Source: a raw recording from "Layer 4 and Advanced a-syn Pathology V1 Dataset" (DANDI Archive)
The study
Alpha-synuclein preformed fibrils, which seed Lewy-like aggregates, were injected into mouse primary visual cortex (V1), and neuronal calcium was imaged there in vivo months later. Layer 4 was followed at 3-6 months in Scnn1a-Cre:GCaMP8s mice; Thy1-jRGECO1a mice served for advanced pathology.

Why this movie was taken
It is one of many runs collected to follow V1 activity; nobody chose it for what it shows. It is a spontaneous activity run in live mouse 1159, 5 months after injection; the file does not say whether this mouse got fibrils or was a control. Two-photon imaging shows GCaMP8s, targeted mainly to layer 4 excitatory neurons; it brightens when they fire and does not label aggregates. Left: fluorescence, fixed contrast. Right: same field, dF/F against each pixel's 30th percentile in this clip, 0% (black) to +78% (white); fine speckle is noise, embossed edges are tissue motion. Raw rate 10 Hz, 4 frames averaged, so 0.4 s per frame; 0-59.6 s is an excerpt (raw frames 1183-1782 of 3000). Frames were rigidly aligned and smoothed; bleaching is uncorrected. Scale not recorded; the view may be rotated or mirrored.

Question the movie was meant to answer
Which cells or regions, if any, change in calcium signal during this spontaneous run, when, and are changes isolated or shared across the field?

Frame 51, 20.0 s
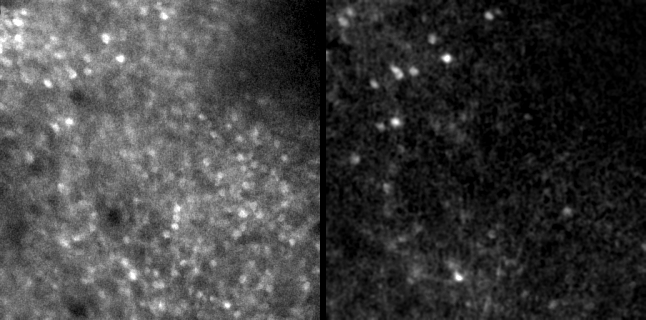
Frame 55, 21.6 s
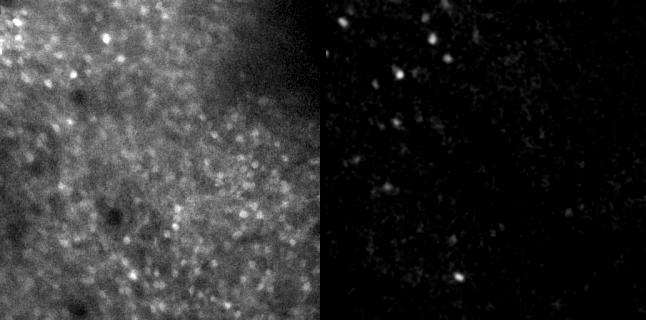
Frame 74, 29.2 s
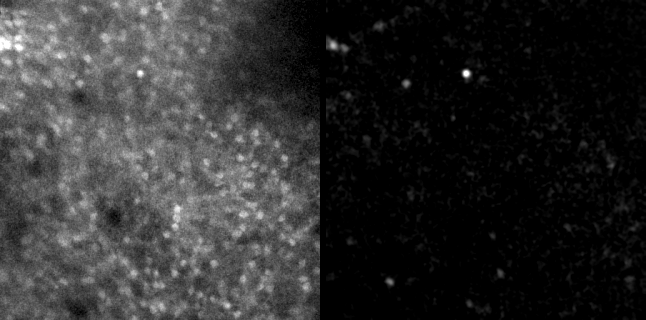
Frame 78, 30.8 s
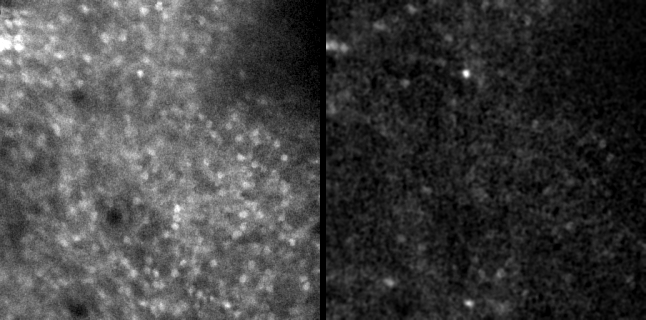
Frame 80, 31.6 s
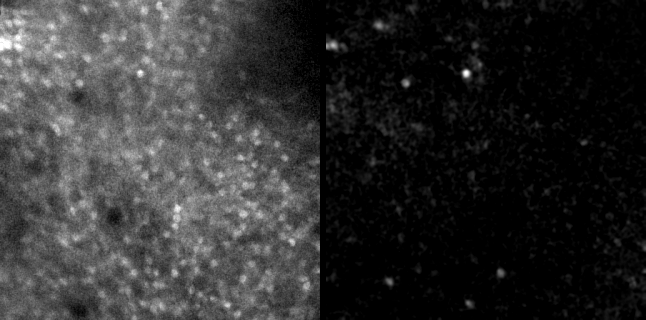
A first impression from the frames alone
The same two neurons fire together in two episodes about 20 s apart, then one returns alone. Frames: both leaders are raised at 18.4 s, strong at 20.0-20.4 s, silent by 23.6 s, and up together again at 38.8-42.4 s. The earlier summary gives a background-subtracted correlation of 0.89. At 47.6-50.8 s the leader nearer the dim corner is moderately active again while the vessel-gap leader shows no clear response, so the pairing is strong but breakable. Known: coactive ensembles recur spontaneously in mouse visual cortex. Inference: shared thalamic or recurrent input that is gated from one episode to the next, rather than a fixed obligatory link. The pair was chosen after the fact from two episodes.

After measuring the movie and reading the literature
Two distant visual-cortex neurons briefly fire in step
In one minute of spontaneous activity, two well-separated neurons in mouse visual cortex brightened together in two episodes about 20 s apart and then partly parted ways, which looks like the loose co-activity already known in this area and cannot be tied to the disease model.

The tests that would settle this could not be run: the full 3,000 unclipped raw frames, the same cells in another session, behaviour, and stimulation of one cell. What follows is one pair in two episodes of one movie.

Two layer 4-targeted neurons, 51 pixels apart, brighten together twice. Both climb from about 17 s, peak near 20-21 s, fall, and rise again at 38.4 s, dip, and hold a plateau until about 44 s. Their background-subtracted correlation is 0.89. They are separate cell bodies: a map seeded on one lights the other as a compact distant spot, and an overlapping neighbour can be unmixed.

Two details are wrong. The vessel-gap cell is not silent at 23.6 s. And the late 'return alone' is mostly not alone: that cell stays weakly raised until about 49.6 s, so the partner is clearly alone only at about 49.6-51.6 s.

Is the pairing more than luck? Evidence against first. Among 3,219 distant pairs of raw traces, shifted data produce a best pair this good 23% of the time. The brightest frames are clipped; on never-clipped rim pixels the detrended test gives p 0.056 and the frame-difference test p 0.84, although rims are noisier. Only 4 of 81 active cells join both episodes, against 1.6 expected, p 0.053. Outside the episodes, after 46 s, frame-to-frame correlation is -0.10. In favour: with slow trends, motion, whole-field brightness and the cell average removed, the pair ranks first of 3,219 by both detrended correlation (0.665, family-wise p 0.008) and frame differences (0.49, p 0.006). A pair-specific link in this minute is therefore likely but not secure.

It is not unusual. Similar linked distant pairs appear in 5 of 5 other movies, and in 4 of 5 after the stricter correction, the exception being the stimulation run. The same two cells could not be sought because the other runs of this mouse do not match the field.

The best reading, an inference, is ordinary selective co-activity within a loose group, perhaps helped by a change of state. Recurring spontaneous ensembles with partial membership are established in layer 2/3 of mouse visual cortex (PMC8376248); only this one layer 4-targeted example is added. Nothing here separates thalamic from recurrent input; in barrel cortex layer 4, recurrent activity dominates ongoing correlation (PMC5027246). Gating is not shown. Nothing can be said about fibrils: treatment is not recorded, and in a related model resting correlations were unchanged (PMC8643497). The record reports no such analysis and no source paper was found.

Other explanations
Probabilities are for exclusive alternatives to the 70% lead.
1) Chance overlap of slow signals picked after the fact: 15%. For: raw p 0.23, two episodes, rim test weak, overlap p 0.053. Against: detrended tests with nuisance removed, p 0.008 and 0.006.
2) Only a wider state change (arousal, movement, eye movement), with no pair-specific link: 10%; it may also contribute to the lead. For: whole-field brightness rises near 20 and 41 s; other cells share the 38.4 s rise. Against: most cells do not join; the link survives mean removal. No behaviour recorded here.
3) Motion, focus, neuropil or display clipping as the sole cause: 4%. For: half of the variance is shared with motion/global terms; clipped peaks; fine test lost on rims. Against: partial r 0.80, r 0.77 in unsaturated frames, neighbour unmixed.
4) Fibril-related hypersynchrony: about 1% as demonstrable here; treatment group unknown, no control identifiable.
The reader's gated shared input is a special case of the lead (8%). The divergences at 22.4-24.4 s and 49.6-51.6 s fit it, but any imperfect correlation would show them.

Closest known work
Nearest: PMC8376248 (passages opened): awake mouse visual cortex layer 2/3; spontaneous ensembles defined from pairwise co-activity against circular shifts, some stable for weeks, some transient. Same: spontaneous co-active V1 cells with partial membership. Differs: layer 2/3, many sessions, ensembles. What is left as new: only one example pair in a layer 4-targeted field, which is not a new phenomenon.
PMC5027246 (passages opened): barrel cortex layer 4; ongoing correlation of excitatory input fell from 0.39 to 0.11 when cortical firing was silenced, arguing for recurrent rather than thalamic origin. Differs in area and method.
PMC8643497 (passages opened): striatal fibril seeding, S1 layer 2/3; pairwise correlation unchanged when stationary, raised during whisking. Differs in area, layer and known treatment.
PMC4338011 (not opened; abstract opening only): spontaneous pair correlations in mouse V1 are increased under anaesthesia.

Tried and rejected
Repeated or spliced frames: none. Contamination of P by the cell at (70,70): rejected by factorisation. Motion, focus and global brightness: reduce but do not abolish the link. Clipping: affects peaks and weakens the fine-structure evidence. Same field in the other mouse-1159 runs: no registration peak. Fixed lead of one cell: not supported; frame differences peak at zero lag, although detrended correlation is slightly asymmetric (0.63 at +1 frame, 0.57 at -1). Three statistics were tried (raw, detrended, differences); tripling the nuisance-corrected p values gives about 0.024 and 0.018.
Could processing produce it? Averaging 4 frames and smoothing cannot link cells 51 px apart, but 0.4 s frames hide true synchrony; the 59.6 s excerpt (600 of 3,000 raw frames) can inflate slow correlations and leaves recurrence untested; fixed contrast clips peaks; the dF/F percentile baseline was not used for the traces; rigid alignment leaves small residual motion.

